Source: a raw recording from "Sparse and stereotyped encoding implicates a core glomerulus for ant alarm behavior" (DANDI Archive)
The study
The authors image odour-evoked calcium responses in the antennal lobes of living clonal raider ants (Ooceraea biroi), giving alarm pheromones, general odorants or paraffin oil (negative control), to ask how alarm pheromones are represented across glomeruli and how alike this is between individuals.

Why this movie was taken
It is one of many recordings, from the bilateral imaging set, and was not chosen for what it shows. The ant is a 91-day-old female worker (ie1-DsRed, ObirOrco-QF2, 15xQUAS-GCaMP6s); GCaMP6s in olfactory sensory neuron axons brightens as calcium rises. 4-Methyl-3-hexanol (48%) is given from 2.3 to 7.3 s (the archive text says from 3 s). Both antennal lobes are in view, one above the other; right is anterior. Two-photon volumes at 0.83 per second, 40 frames, 0 to 47.18 s; 0.77 µm per pixel. Left panel: fluorescence, maximum projection of 8 planes (35-140 µm deep, 15 µm apart), dim planes brightened. Right panel: largest dF/F among those planes against the first two volumes, black 0% or less to white +202%; falls are not shown. Planes were shifted to cancel sideways movement, but depth drift and bleaching are uncorrected; movement or drift can give speckle, patches or bright edges. Projection hides depth.

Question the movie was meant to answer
Does calcium in the sensory axons of either antennal lobe change around the odour pulse, and if so where, when and how alike on the two sides?

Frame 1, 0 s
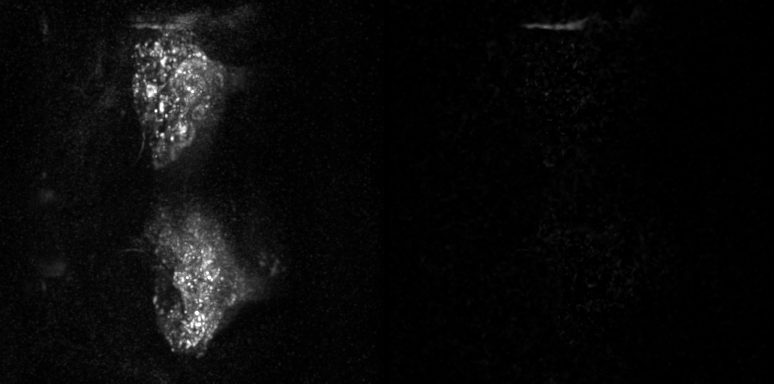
The two antennal lobes, the ant's first odour-processing centres, are at rest, about two seconds before the odour. Olfactory sensory neurons in each antenna send axons down the antennal nerve into the lobe on their own side, where those sharing a receptor generally converge on one glomerulus. Clonal raider ants have roughly 500 glomeruli, so an odour can be encoded by which ones become active. GCaMP6s is expressed with the receptor partner Orco, so the signal reports calcium entering sensory axons and their terminals as they fire, not the activity of local or projection neurons.

Resting fluorescence fills both lobes with a grainy mosaic, probably clustered axon terminals, and each narrows anteriorly, where the antennal nerve should enter. The brightest spots show dense axons or high indicator levels as much as resting calcium. The dF/F map is almost empty over both lobes, partly because this volume belongs to its own baseline; the streak beside one lobe lies outside the neuropil and is probably tissue movement.

The experiment now tests 4-methyl-3-hexanol, an ant alarm pheromone known from the head of another species, Tetramorium impurum. The alarm compounds identified in this ant's own head are the related 4-methyl-3-heptanone and 4-methyl-3-heptanol (PMC9941220), which activate only a few of its glomeruli (PMC11265976). Receptors tuned to the hexanol should raise calcium in their glomeruli, perhaps a small matching set on both sides, but a broad response or none remains possible.

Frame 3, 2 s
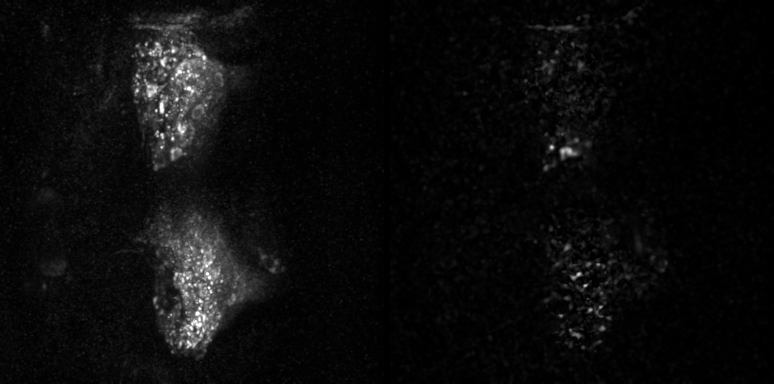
The brain seems to have moved just as the odour was due to arrive, so an early calcium response cannot yet be separated from tissue motion. Both lobes stayed quiet for the first two volumes, which also serve as the baseline; in this one, dF/F rises by about 10% on average as fine speckle through both. The resting mosaic is also rearranged and tissue outside the neuropil shifts, as expected if the brain moved in depth. Paraffin oil alone brings speckle of the same strength at the same moment in this ant, so the movement is not a reaction peculiar to this odour; a muscle contraction or the switch of air could cause it.

A compact cluster brightens at the medial tip of the first lobe, the end facing its partner. It is larger and more coherent than the speckle, but it is probably glomeruli moving into the imaged planes: the tip's resting pattern changed too, and the same tip lights up in the paraffin-oil trial. The other lobe shows no clear medial match. The places where an odour response could be expected to stand out are still level with the speckle around them.

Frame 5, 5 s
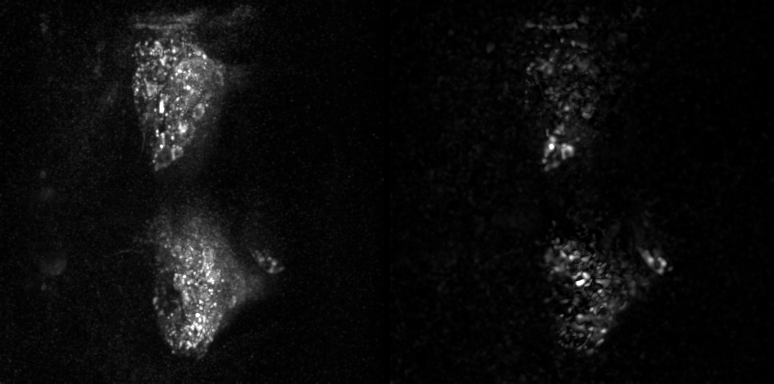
Two and a half seconds into the pulse, the brain is still unsteady, and most of the new signal in both lobes is movement. The first lobe's medial cluster nearly vanished in the volume after it appeared, then returned. So sharp a loss with odour still due is hard to explain by GCaMP6s decay, and the cluster began before the archive's 3 s onset. With paraffin oil alone the same tip of this ant's lobe brightens, fades and returns over the same three volumes, so glomeruli moving in and out of the imaged planes are the likeliest cause.

The second lobe gains broader patches on its medial-posterior side, facing its partner, and a very bright compact pair near its middle. The pair's site also flares at this moment in the paraffin-oil trial, so it too is probably displaced tissue. More interesting is a smooth, faint rise of about 36% at the second lobe's anterior-lateral edge. Sensory terminals there may be starting to gain calcium, although the rise is no stronger than the speckle elsewhere in the lobe.

The cluster beside the second lobe's anterior taper lies outside the glomerular neuropil and came into view in the raw signal, so it probably shifted into focus.

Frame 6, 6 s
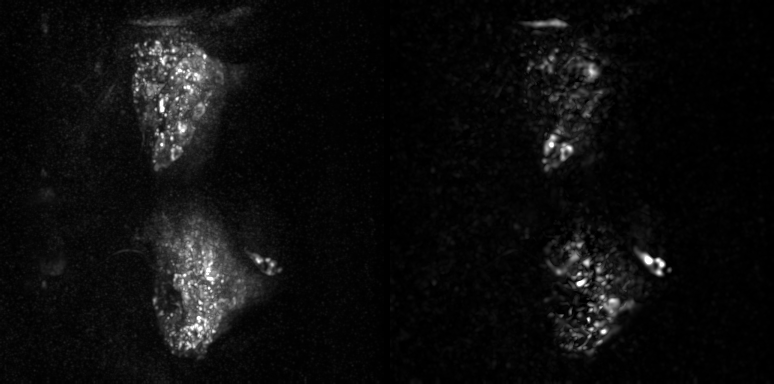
Sensory terminals near the anterior margin of both lobes are now probably gaining calcium, about a second before the pulse ends. In the first lobe a compact spot just inside the nerve-side taper jumps from about 18 to 76% above baseline within one volume. In the second, a smoother, broader patch rises from 36 to 97% at the anterior-lateral edge and extends toward the margin. Both now stand above the surrounding speckle. Their roughly mirrored positions are what glomeruli receiving matched receptor input from the two antennae would give, although projection hides whether their depths match.

The first lobe's medial cluster keeps its shape and strength from the previous volume, which fits a lasting change in depth as well as sustained firing. The second lobe's medial-posterior patches rearrange, leaving a curved rim, and the central pair loses most of one member, as displaced tissue would.

Movement continues, because the non-glomerular cluster beside the second lobe and the streak beyond the first lobe also brighten. It does not readily explain the anterior-lateral pair: paraffin oil alone also displaces this ant's brain, yet leaves those two sites within about 15% of baseline, and a second presentation of the same odour raises both.

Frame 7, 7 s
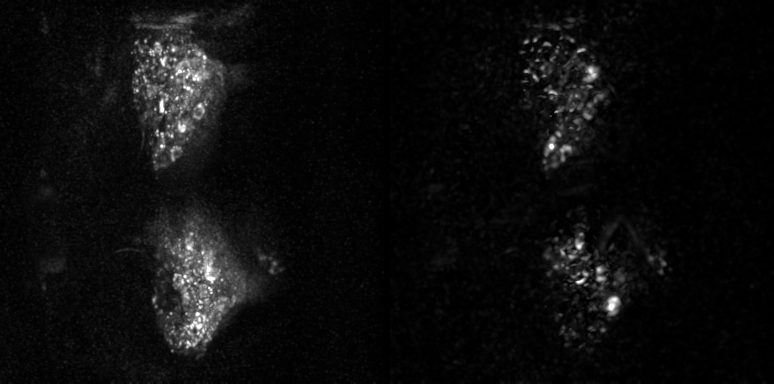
Sensory axons in a few anterior glomeruli are now raising calcium on both sides, as the pulse is about to end. In the second lobe, the anterior-lateral patch stays in place, reaches about 126% and condenses into a strong, rounded, glomerulus-sized signal, and a fainter pair just medial to it strengthens. A compact patch nearer the lobe's medial end also rises clearly. In the first lobe, the spot inside the nerve-side taper reaches about 93% and a chain of rounded patches rises beside it along the anterior margin.

These signals grow while the non-glomerular cluster and the streak beyond the first lobe fade sharply, so they do not follow those signs of movement. That strengthens the case for odour-driven calcium at roughly mirrored sites, though unequal in strength. GCaMP6s accumulating during sustained firing would explain the build-up.

The brain has still shifted: thin crescents line the first lobe's posterior-lateral part, and faint strands appear outside the second. The first lobe's medial cluster weakens slightly while the odour is still on, so it remains a doubtful response.

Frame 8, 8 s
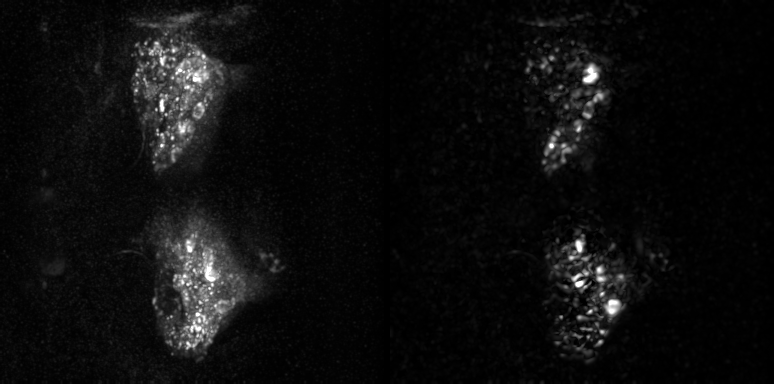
Sensory axons near the anterior-lateral margin of both lobes hold strongly raised calcium about a second after the pulse was due to end, and the two sides now match in strength. In the first lobe, the spot inside the nerve-side taper grows into a strong, two-part signal of about 156%, equal to the second lobe's rounded patch, which is also still rising. The second side was only slightly ahead on the way up. Raw fluorescence has roughly doubled at both sites, each about 12 µm across, a plausible size for a glomerulus. The weaker sites just medial to each, the chain in the first lobe and the pair in the second, also strengthen, and the second lobe's compact medial-posterior patch flares to about 108%. Matched receptor input from the two antennae would explain the mirrored main pair. A rise past offset fits slow GCaMP6s kinetics, lingering odour or continued firing; the frames cannot separate these.

The second lobe is still moving: elongated, stripe-like speckle spreads through its centre and lateral part, so the central pair is doubtful. The first lobe's posterior-lateral crescents fade while its anterior signal grows, which further favours calcium there.

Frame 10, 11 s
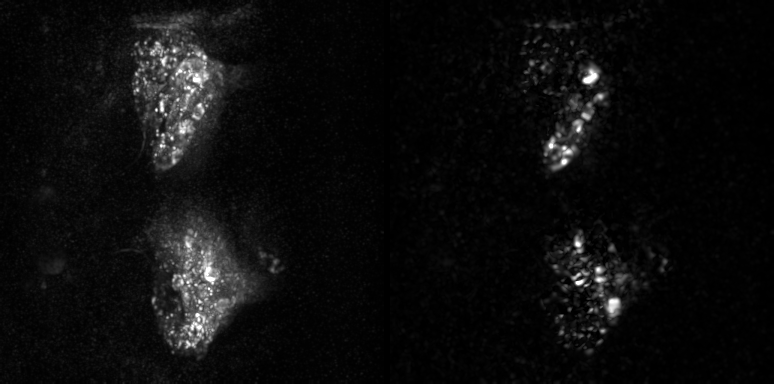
Sensory terminals at the anterior-lateral sites of both lobes probably still hold raised calcium about 3.5 s after the pulse was due to end. The second lobe's rounded patch and the weaker pair medial to it keep their places while speckle around them thins and the non-glomerular cluster flares and fades. That independence from movement further supports calcium. The first lobe's matching spot contracts to a bright crescent, perhaps early decay or a small shift in depth, while the chain beside it stays clear.

Such persistence suggests that GCaMP6s decay is not the only factor: lingering odour or continued firing may be prolonging the signal, although depth drift could add to it and the display's upper limit could hide a modest fall.

The first lobe's medial cluster strengthens after the odour and gains a bright rim along the tip as its resting pattern changes, so movement probably contributes there. The second lobe's striped central pair also remains doubtful.

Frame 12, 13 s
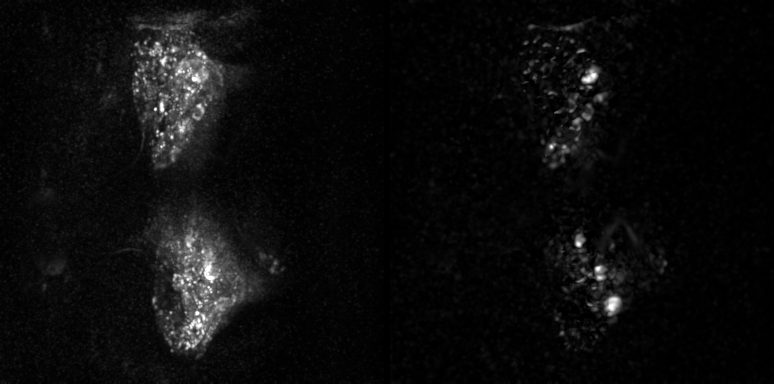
Calcium in the sensory terminals at the matched anterior-lateral sites is still high about 6 s after the pulse was due to end but has begun a slow fall. Both signals are now about 15 to 25% below their peak, and to a similar degree on the two sides. The first lobe's spot regains its two-part form, so its crescent shape at 11 s was probably a small depth shift on top of this decline. In the second lobe, the rounded patch and the pair medial to it stay in place, the pair with no loss yet. So slow a fall suggests lingering odour or continued firing.

The first lobe's medial cluster held for a volume, then lost most of its strength and its rim in the next, and the neighbouring chain dimmed with it. The resting pattern there changed, crescents reappeared in the posterior-lateral part, and a faint arch arose outside the second lobe, so movement explains this sudden loss better than decay. The chain itself remains a credible response, because the same patches rise in a second presentation of this odour to this ant and not with paraffin oil.

The second lobe's striped central pair has gone, consistent with motion. The compact medial-posterior patch persists at over half its peak as the speckle around it thins, making it a better candidate for calcium, but without a reliable match in the first lobe.

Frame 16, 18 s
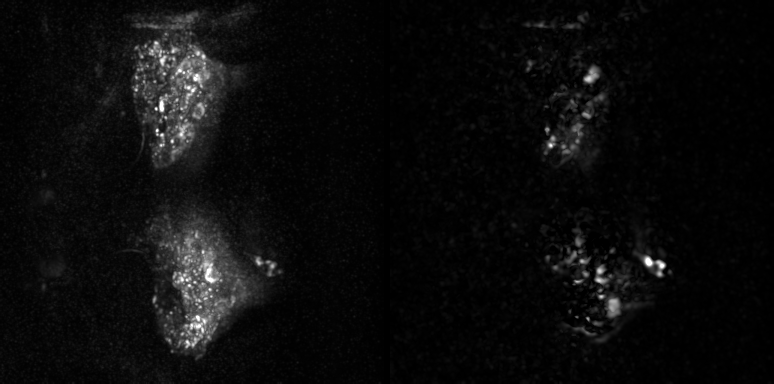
Calcium in the sensory terminals keeps falling slowly at the matched anterior-lateral sites, to about 60% of its peak on both sides some 11 s after the pulse was due to end. The second lobe's rounded patch declines gradually, while the first lobe's spot holds near 120 to 130% until about 17 s before shrinking and dimming. The second lobe's medial-posterior patch fades stepwise to about a third of its peak, as declining sensory firing would produce.

The brain was steadier around 15 to 16 s: speckle thinned and the non-glomerular cluster stayed faint, yet both anterior-lateral signals, the pair medial to the second lobe's patch and the first lobe's chain remained. Signals that persist while the tissue is quiet are more likely to be raised calcium than moving edges.

Movement then returned: the non-glomerular cluster flared, and streaks now outline the second lobe's lateral edge. The sharpest part of the latest dimming and the pair's fragmentation may therefore be partly depth shift. The first lobe's medial cluster reappeared with this movement, so it remains doubtful.

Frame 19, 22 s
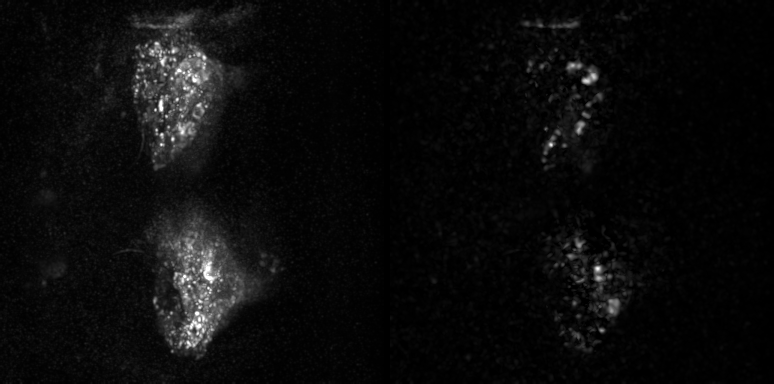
Sensory terminals at the anterior-lateral sites of both lobes still hold about half of their peak signal nearly 15 s after the pulse was due to end. The first lobe's spot rebounded by 19 s and now forms a hook extending posteriorly, and the second lobe's rounded patch dims in small steps. These wobbles of movement ride on a steady decline that is alike on the two sides, with the signal halving in roughly 10 to 12 s.

As the brain settled, the second lobe's non-glomerular cluster and lateral streaks faded, and a bright crescent near its centre lasted one volume. The pair medial to the rounded patch became compact again, so its fragmentation was probably a depth shift. The first lobe's chain also resolves into separate rounded patches, while its medial cluster shrinks to a row of spots along the tip's posterior edge and remains doubtful.

GCaMP6s alone usually decays within seconds, so lingering odour or continued firing probably sustains these signals. A lasting depth offset is a poor explanation, because the same sites fade at a similar pace when this ant is given the odour again, and paraffin oil does not raise them even though the brain moves.

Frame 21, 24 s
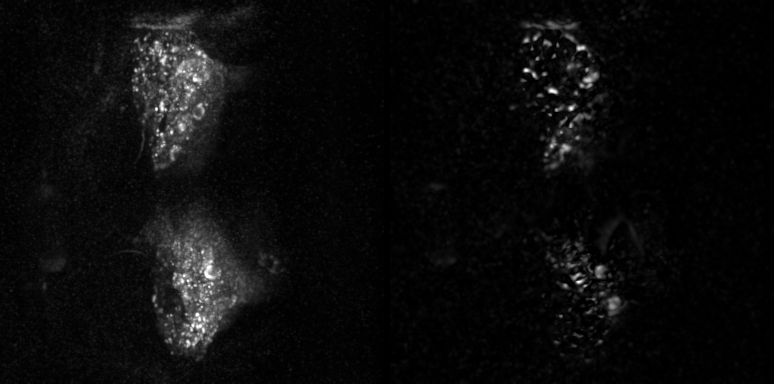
The brain jerked again, probably through a muscle contraction, so most of the new signal is displacement rather than fresh sensory firing. The lobes were fairly steady until 23 s, although the first lobe's medial row brightened. Within one volume, small crescents then spread through the first lobe and striped speckle through the second, while the resting mosaic rearranged. The faint arch outside the second lobe also returned, as at 13 s, so a similar displacement has probably recurred.

The second lobe's rounded patch keeps its place and about two-fifths of its peak strength, about 17 s after the pulse was due to end, and its medial companion remains as one rounded spot. A signal that holds its place through the jerk fits a slow decline of calcium in these terminals. In the first lobe, the anterior-lateral spot survives as a crescent, but the hook's lateral arm and the separate chain patches are no longer distinct. The medial row becomes a branched cluster as the brain moves, which further weakens it as a response.

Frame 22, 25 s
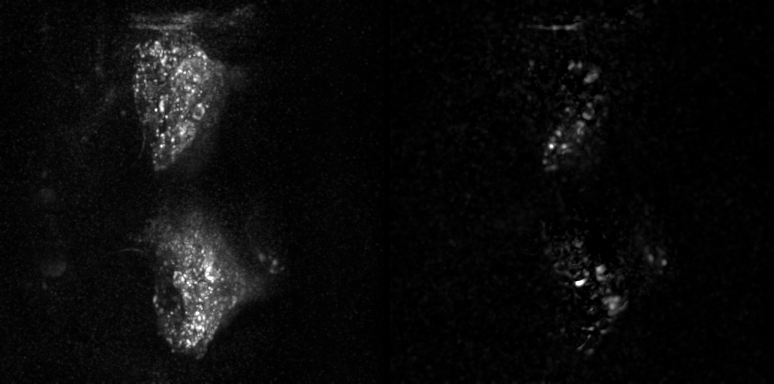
The brain has sprung back from its jerk, and the sensory terminals regain much of the pattern they had before it. Crescents throughout the first lobe vanish within one volume, as does the arch outside the second; so abrupt and widespread a loss is more like tissue returning to place than GCaMP6s decaying.

In the first lobe, the anterior-lateral spot becomes a rounded patch again, though dimmer, with two small spots posterior-lateral to it where the hook's arm lay. The separate chain patches also return, so displacement, not falling calcium, had probably hidden them. The second lobe's rounded patch and medial companion stay in place, the former somewhat weaker. Calcium probably remains raised nearly 18 s after the pulse was due to end, at roughly a quarter to two-fifths of the peak signal, and the slow decline continues beneath the movement.

The second lobe is less settled: a compact central crescent flares and the non-glomerular cluster brightens, so movement probably drives both. The first lobe's medial cluster reverts to spots along the tip's posterior edge and remains doubtful.

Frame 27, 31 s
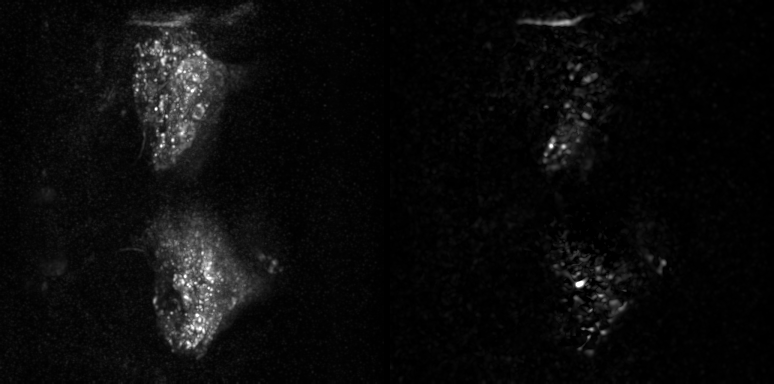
Calcium in the sensory terminals at the anterior-lateral sites of both lobes has fallen to under a quarter of its peak signal, nearly 24 s after the pulse was due to end, continuing the slow decline seen since about 10 s. The first lobe's spot is still distinct and two-part at 28 s, at about a third of its peak, then weakens further. The second lobe's rounded patch fades in parallel, and its medial companion sinks into the surrounding speckle. Near-equal loss on both sides fits waning sensory input. The streak beyond the first lobe lengthens and brightens meanwhile, so slow drift in depth could contribute a little.

The second lobe rocks between positions: its central spot flares at 28 s, falls at 29 s and returns at 30 s, and its lateral edge brightens and fades in the same order. GCaMP6s calcium signals would hardly alternate so quickly and so closely with a tissue edge, so displacement explains both. The first lobe's medial cluster strengthens at 28 to 29 s, then shrinks, and remains doubtful.

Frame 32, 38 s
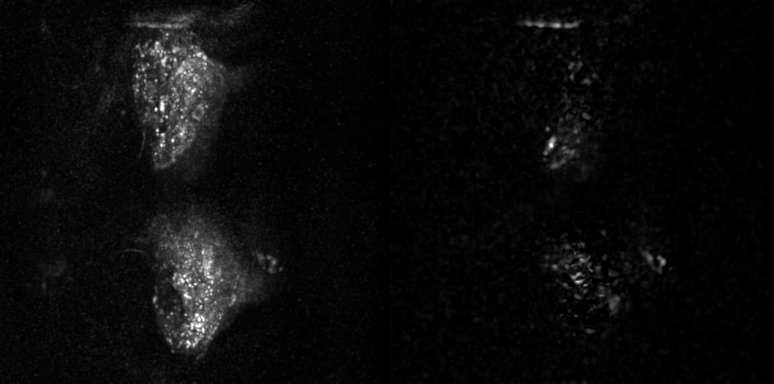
Sensory terminals at the anterior-lateral sites probably now hold only a weak residue of raised calcium, a tenth to a fifth of the peak signal, about 30 s after the pulse was due to end. The second lobe's rounded patch stays faint but smooth and in place through another displacement. In the first lobe, the matching spot is weak and changeable, briefly brightening at about 35 s while the brain is displaced, and the nearest chain patches dim by 38 s. This is the tail of the slow decline, as waning sensory input would give, although bleaching and drift blur so small a signal.

The brain was displaced from about 33 to 35 s: crescents spread through the first lobe's posterior-lateral part, and the arch outside the second lobe appeared while the non-glomerular cluster nearly vanished. By 36 s these reversed, so the tissue probably sprang back, as at 25 s.

The first lobe's medial cluster surged at 34 s, fell by the next volume, then returned as a bright spot on a partial rim. The second lobe's central signal also reshaped repeatedly. Movement explains both better than renewed firing.

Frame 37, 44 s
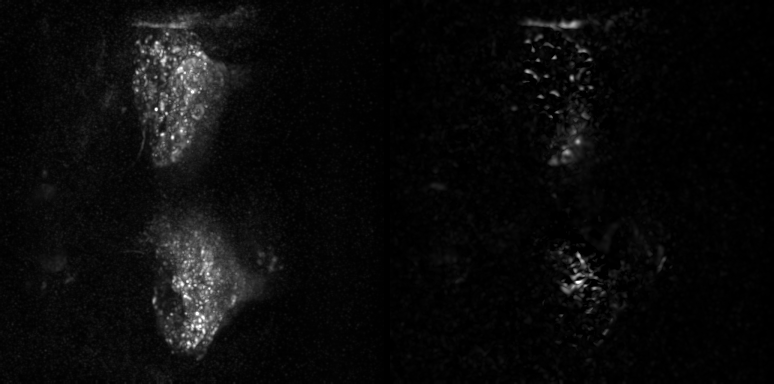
Sensory terminals at the anterior-lateral sites no longer show a calcium signal that can be told apart from movement, about 36 s after the pulse was due to end. The second lobe's rounded patch narrows to a crescent at 39 s, reappears faintly at 42 s and is lost in speckle by 44 s. The first lobe's spot flickers weakly, then disappears among crescents. Sensory input has probably waned, but displacement could hide a residue.

The brain swings between positions, probably through muscle contractions. At 41 s the second lobe's non-glomerular cluster flares with its lateral edge and a broad medial-posterior patch, and all three collapse within one volume, faster than GCaMP6s would usually decay. This broad patch lies posterior to the compact medial-posterior site that was raised at 13 s. That site stays near baseline during the flare, so the flare does not count against calcium having risen there earlier. By 44 s crescents fill the first lobe's posterior-lateral part and the faint arch returns outside the second, as in earlier displacements.

The first lobe's medial cluster reshapes at 42 s and dims by 44 s during this shift, so it remains doubtful.

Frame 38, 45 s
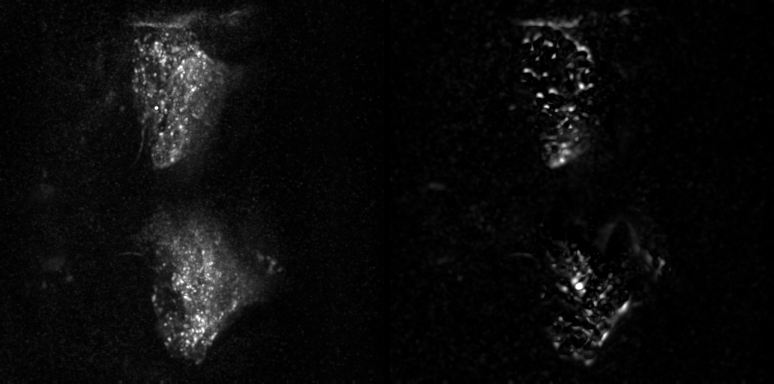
The brain is displaced further, probably by continuing muscle contraction, so the sensory terminals' calcium cannot be read in this volume. Within about a second, the first lobe's scattered crescents thicken into a honeycomb of rims around dark centres, as expected when glomeruli move out of register with their baseline positions. The resting mosaic is rearranged in both lobes, and structures outside the neuropil change too: the arch beside the second lobe strengthens, and a thin arc appears behind it.

The second lobe's anterior-lateral margin lights up as a long, straight band near the earlier rounded patch. It follows the lobe's boundary instead of filling a glomerulus, so it is more likely a shifted edge than renewed sensory firing about 38 s after the pulse was due to end. The second lobe's central streaks become compact round spots, and the first lobe's medial tip brightens; both change with the movement, so neither is good evidence for calcium.

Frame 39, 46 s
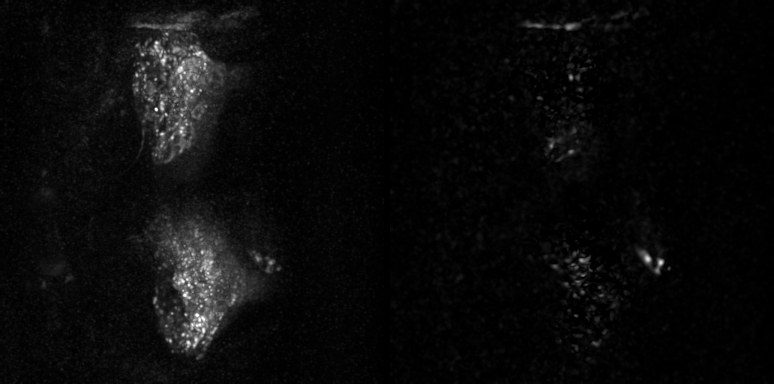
The brain springs back within one volume, and sensory terminals in both lobes now appear close to resting calcium, about 39 s after the pulse was due to end. The first lobe's honeycomb, the arch and arc outside the second, and the second's marginal band and bright central spots all collapse together, so displacement rather than firing produced them.

At 25 s a similar return restored the anterior-lateral signals. Now the second lobe's rounded patch is absent, and only small spots remain near the first lobe's nerve-side taper, little stronger than speckle. This suggests that the matched signals have genuinely waned, as calcium would once sensory input ends, although tissue returning nearer its baseline depth could also remove them. The return is incomplete: the second lobe's non-glomerular cluster flares and the streak beyond the first lobe persists.

The first lobe's medial tip dims sharply with the same movement, leaving a few spots, so it remains doubtful as a response.

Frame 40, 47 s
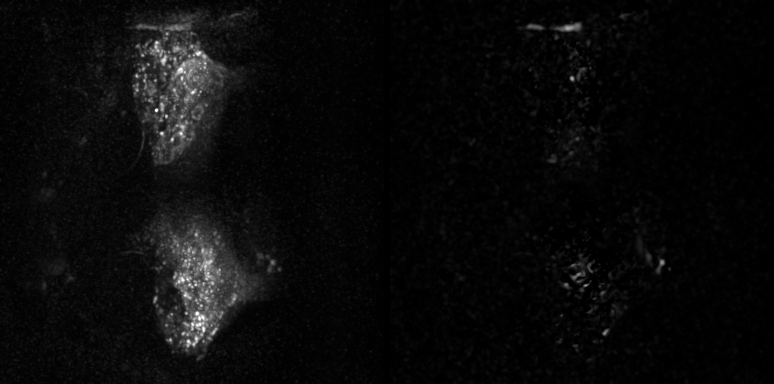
Sensory terminals in both lobes stay close to resting calcium about 40 s after the pulse was due to end, and the recording closes with the brain still moving. Curved rims form in the second lobe's medial-posterior part as the faint arch outside it starts to return and the non-glomerular cluster fades, so another displacement is probably beginning. The first lobe's medial tip dims further with no link to the odour, and it remains a doubtful response.

At the anterior-lateral sites, only a small spot with a crescent persists near the first lobe's nerve-side taper, and a small spot lies on the second lobe's margin. Neither restores the earlier patches, which supports waning of the signal.

Overall, the best evidence for an odour response is the roughly mirrored anterior-lateral pair, which strengthened from about 6 to 8 s and faded slowly over some 30 s, along with the weaker first-lobe chain and the second lobe's paired and medial-posterior sites. Matched receptor input probably drove the mirrored pair. The same sites rise when this ant is given the odour again and stay quiet with paraffin oil, so movement alone is an unlikely cause. Whether they are specific to this odour remains open.

